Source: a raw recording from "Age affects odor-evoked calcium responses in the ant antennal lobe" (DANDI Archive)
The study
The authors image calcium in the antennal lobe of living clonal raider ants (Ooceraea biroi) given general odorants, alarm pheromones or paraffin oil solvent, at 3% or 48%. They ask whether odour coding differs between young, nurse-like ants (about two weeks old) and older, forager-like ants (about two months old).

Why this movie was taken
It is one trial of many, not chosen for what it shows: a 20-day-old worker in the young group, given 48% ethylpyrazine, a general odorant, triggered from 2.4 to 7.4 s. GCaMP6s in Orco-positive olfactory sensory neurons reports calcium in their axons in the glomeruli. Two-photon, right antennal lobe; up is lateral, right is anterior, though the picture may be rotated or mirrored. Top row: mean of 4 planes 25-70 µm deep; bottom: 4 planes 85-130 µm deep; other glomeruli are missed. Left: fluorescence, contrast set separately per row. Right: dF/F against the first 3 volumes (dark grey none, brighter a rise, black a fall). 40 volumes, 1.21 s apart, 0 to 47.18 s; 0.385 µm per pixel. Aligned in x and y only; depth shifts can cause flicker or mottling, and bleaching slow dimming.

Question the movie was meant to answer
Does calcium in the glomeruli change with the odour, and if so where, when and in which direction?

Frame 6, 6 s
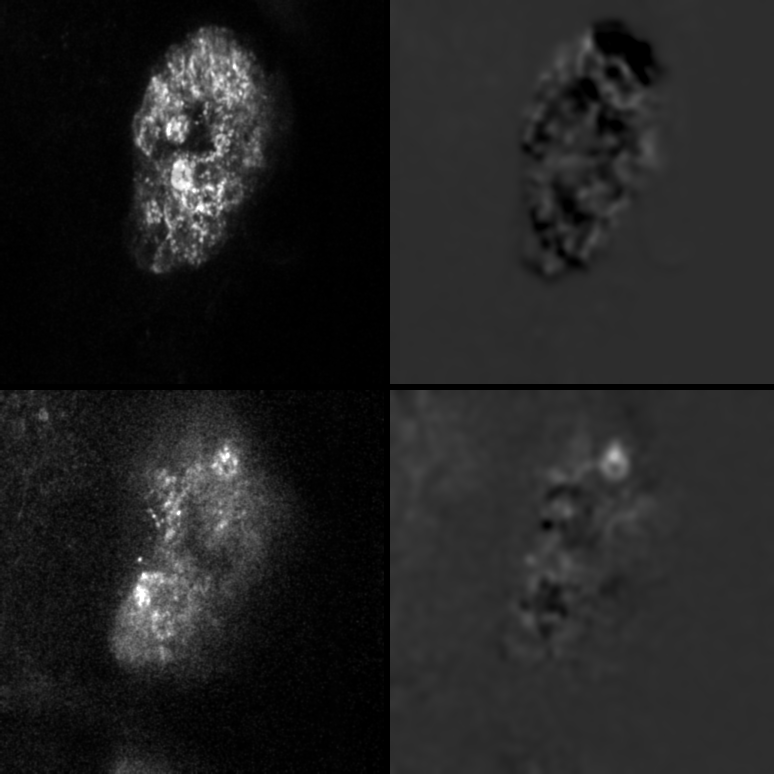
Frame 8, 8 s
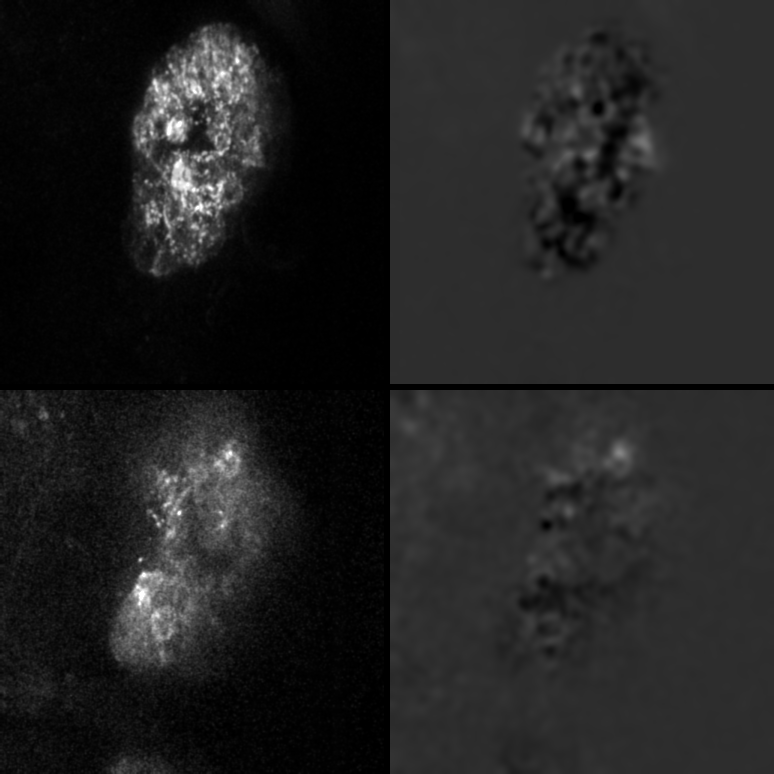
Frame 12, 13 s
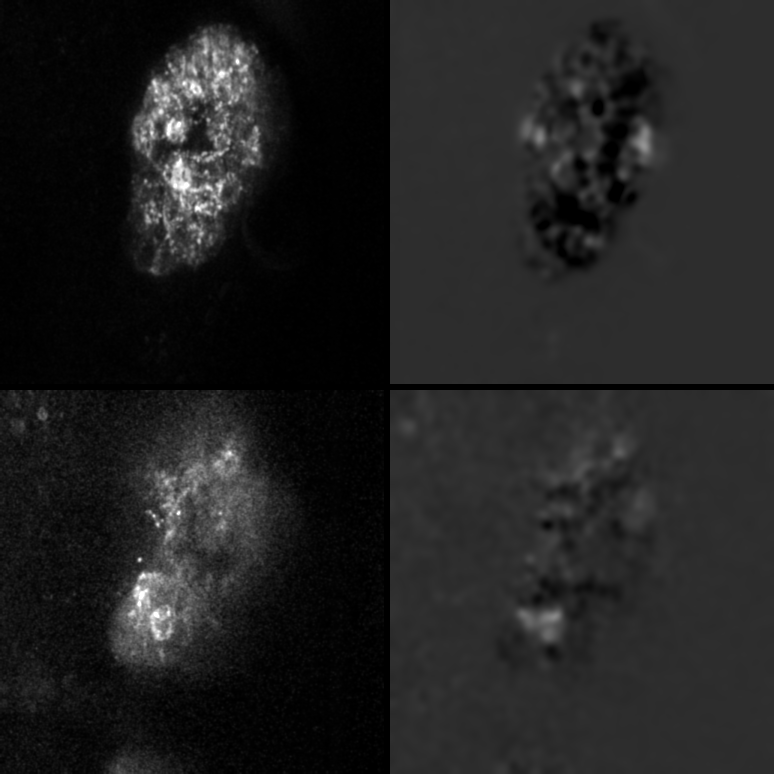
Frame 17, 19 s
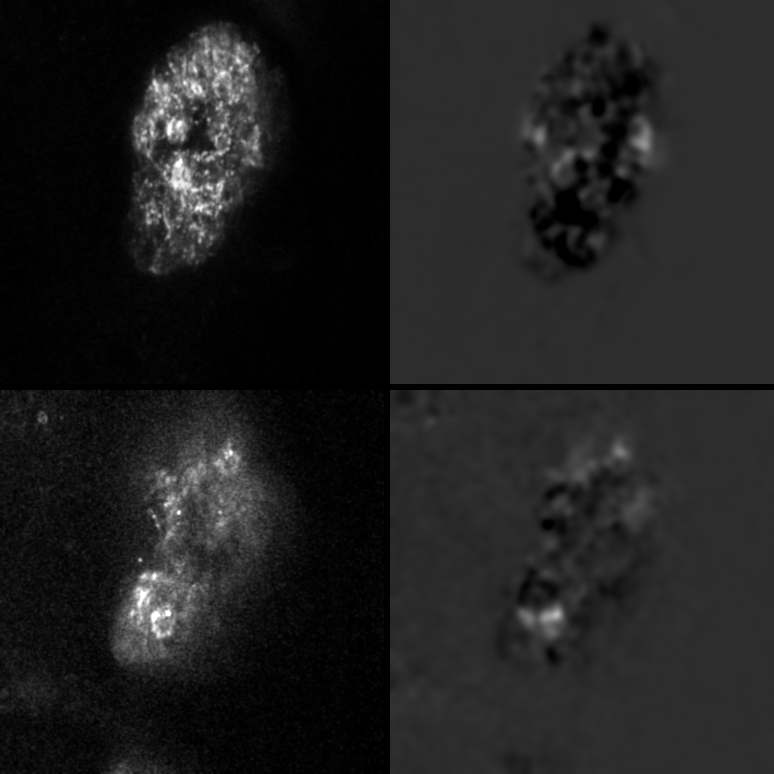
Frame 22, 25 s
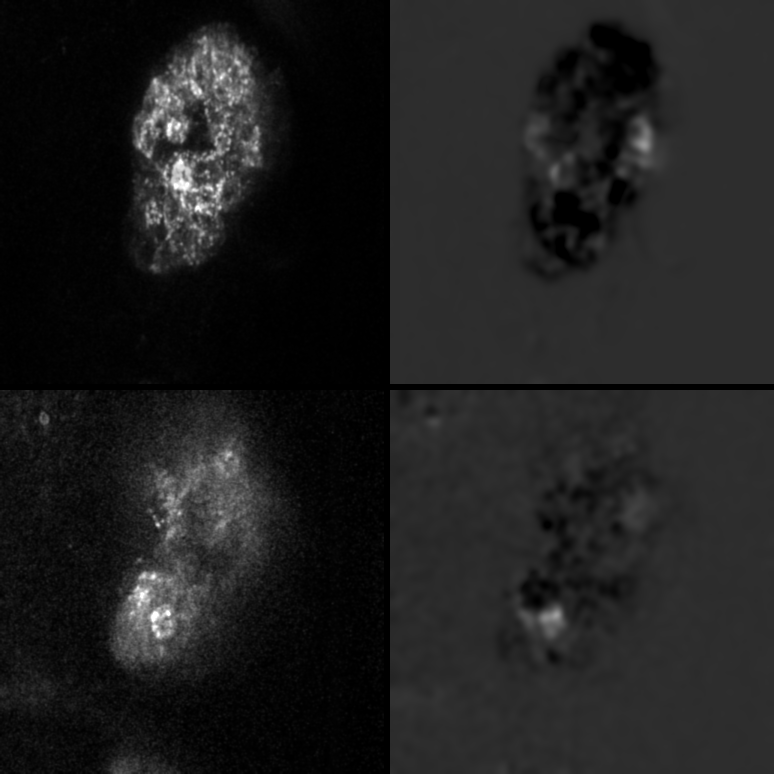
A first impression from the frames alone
Three glomeruli with different onsets and durations after one pulse. The anterior patch starts at about 6 s and persists. The posterior starts at about 8 s, peaks near 18 s and is near baseline by 27 s. The ring starts at about 10 s, after the valve closed, and fades slowly. By the notes the sequence recurred in a steady second trial. If all receptors saw the same odour time course, a single delivery curve cannot directly give three shapes, although different sensitivity thresholds could. The ring could be a late low-sensitivity response, an offset response or one released from inhibition (inference). Identity could therefore be carried partly in timing.

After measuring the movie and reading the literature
One ant glomerulus lights up later than others
In one ant smelling ethylpyrazine, a deep glomerulus began to respond one to three seconds after two shallower ones in both trials examined; why it is late is untested, and the apparent early fading of one of the other glomeruli was largely dimming of the whole picture.

Limits first: the tests that would name a cause (solvent, pulse length, concentration in one ant, odour measured at the antenna) could not be run, and two of my own checks went against the simple account.

What is seen. In one ant, a ring-shaped deep medial glomerulus, visible before odour, brightens in place later than two shallow patches in 2 of 2 ethylpyrazine trials. Its half rise is 10.1 and 10.2 s, against 7.8 and 9.0 s for the anterior. The lag of 2.2 and 1.2 s exceeds the roughly 0.44 s that plane scan order could add, and survives every change of disc position, size and correction tried. The anterior and posterior swap order between trials, so there are two onset classes, not three. Clear recurrence in other ants is 0 of 2; one has a weak, noisy candidate.

The durations are weak. The shallow lobe dims by about 15% by 27 s; corrected, the posterior is then still at about 0.7 of plateau in both trials, though it falls faster later. The ring's own fading differs between trials.

Could the processing do it? Each row averages four planes aligned only in x and y, so depth motion and mixing of glomeruli can change amplitudes. They spoil the posterior annulus trace here. They do not readily produce the same ring delay in a steady trial, but mixing cannot be excluded. Baseline choice and bleaching affect durations far more than the rise.

Why late? Ethylpyrazine responses rise slowly in three ants while ethanol and 4-methyl-3-heptanone are mostly at half maximum by 6 s in shallow planes, so gradual odour build-up with a higher ring threshold is natural (about 45%). But with ethanol the ring still lags by about 2 s, where a threshold on a faster rise predicts less; that signal is weak and diffuse. The ring also fits as a fixed function of the anterior trace, yet simulated delays fit as well, so this does not help choose. An intrinsic delay or inhibition (about 30%) stays open. A valve-locked offset response is disfavoured, because ethanol's ring rise is over 2 s earlier under the same valve timing, but not excluded.

The source plots general odorants for six glomeruli and mentions changed dynamics in one case; figures could not be viewed. The nearest opened result is on, off and prolonged responses in fly receptor axons with measured pulses; ant projection neurons also vary in timing. What is left is one late glomerulus in one ant, cause unknown.

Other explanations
1) A delay special to this glomerulus (slow receptors or axons, or release from inhibition), about 30%. For: late with two odorants in one ant, lag not shortened by ethanol; in the repeat the ring is at -0.06 to -0.09 before rising. Against: no such dip in main; the deep lobe also dips then; ethanol signal diffuse.
2) Offset response, about 12%. For: onset is close to the likely odour end at the ant (inferred 9-10 s). Against: half rise is 7.1-7.8 s with ethanol against about 10.1 s with ethylpyrazine under the same valve timing, so not locked to the valve; the simulated offset model fits less well in main and is not excluded in the repeat (0.91 inside 0.81-0.92). Different clearance of odorants could rescue it.
3) Depth motion or averaging of 4 planes mixing neighbouring glomeruli, about 8% for the ring. Mixed planes cannot be separated here. Against: in-place brightening in a steady trial. Motion does corrupt the main posterior annulus trace and deep lateral spot.
4) Bleaching or focus loss: not the ring's rise, but over half of the posterior's apparent fall by 27 s.
5) Other or mixed causes, about 5%.

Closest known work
Nearest opened: PMC5960692 (passages), Drosophila receptor axons, GCaMP: on, off and prolonged responses all common, with near-square pulses checked by photoionisation detector. Same cell stage and signal; differs: fly, delivery measured.
PMC2841603 (opened, passages): ant Camponotus fellah, projection neurons; time to peak varies by glomerulus and odour, some peaking after stimulus end. Same: ant glomeruli; differs: output neurons, 1 s pulse.
PMC3499765 (opened, passages): fly OSN latency depends on receptor type, sub-second.
PMC11265976 (source, opened).
PMC6581506 (abstract only): sustained fly receptor-axon calcium. PMC3325939 (abstract only): diverse lobster receptor-neuron patterns.
Hart et al. 2023 not openable under the id I recalled and not found by search.
Left as new: only one late medial glomerulus in receptor axons of one clonal raider ant.

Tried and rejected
Tight response-defined masks: main posterior dominated by depth jumps; its ring t50 was 9.8 s, same conclusion. Posterior annulus in main gives a false 4.8 s. Deep lateral spot swings with motion. Half-rise maps: ring latest in this ant, shallow patches mixed. rec_16040368: a deep lateral-anterior glomerulus has t50 about 8.2 s, earlier than its anterior patch (about 9.2-9.7 s, wide interval), so deep is not always late and the order differs in that ant. The fixed-function test was rejected as evidence after simulation.

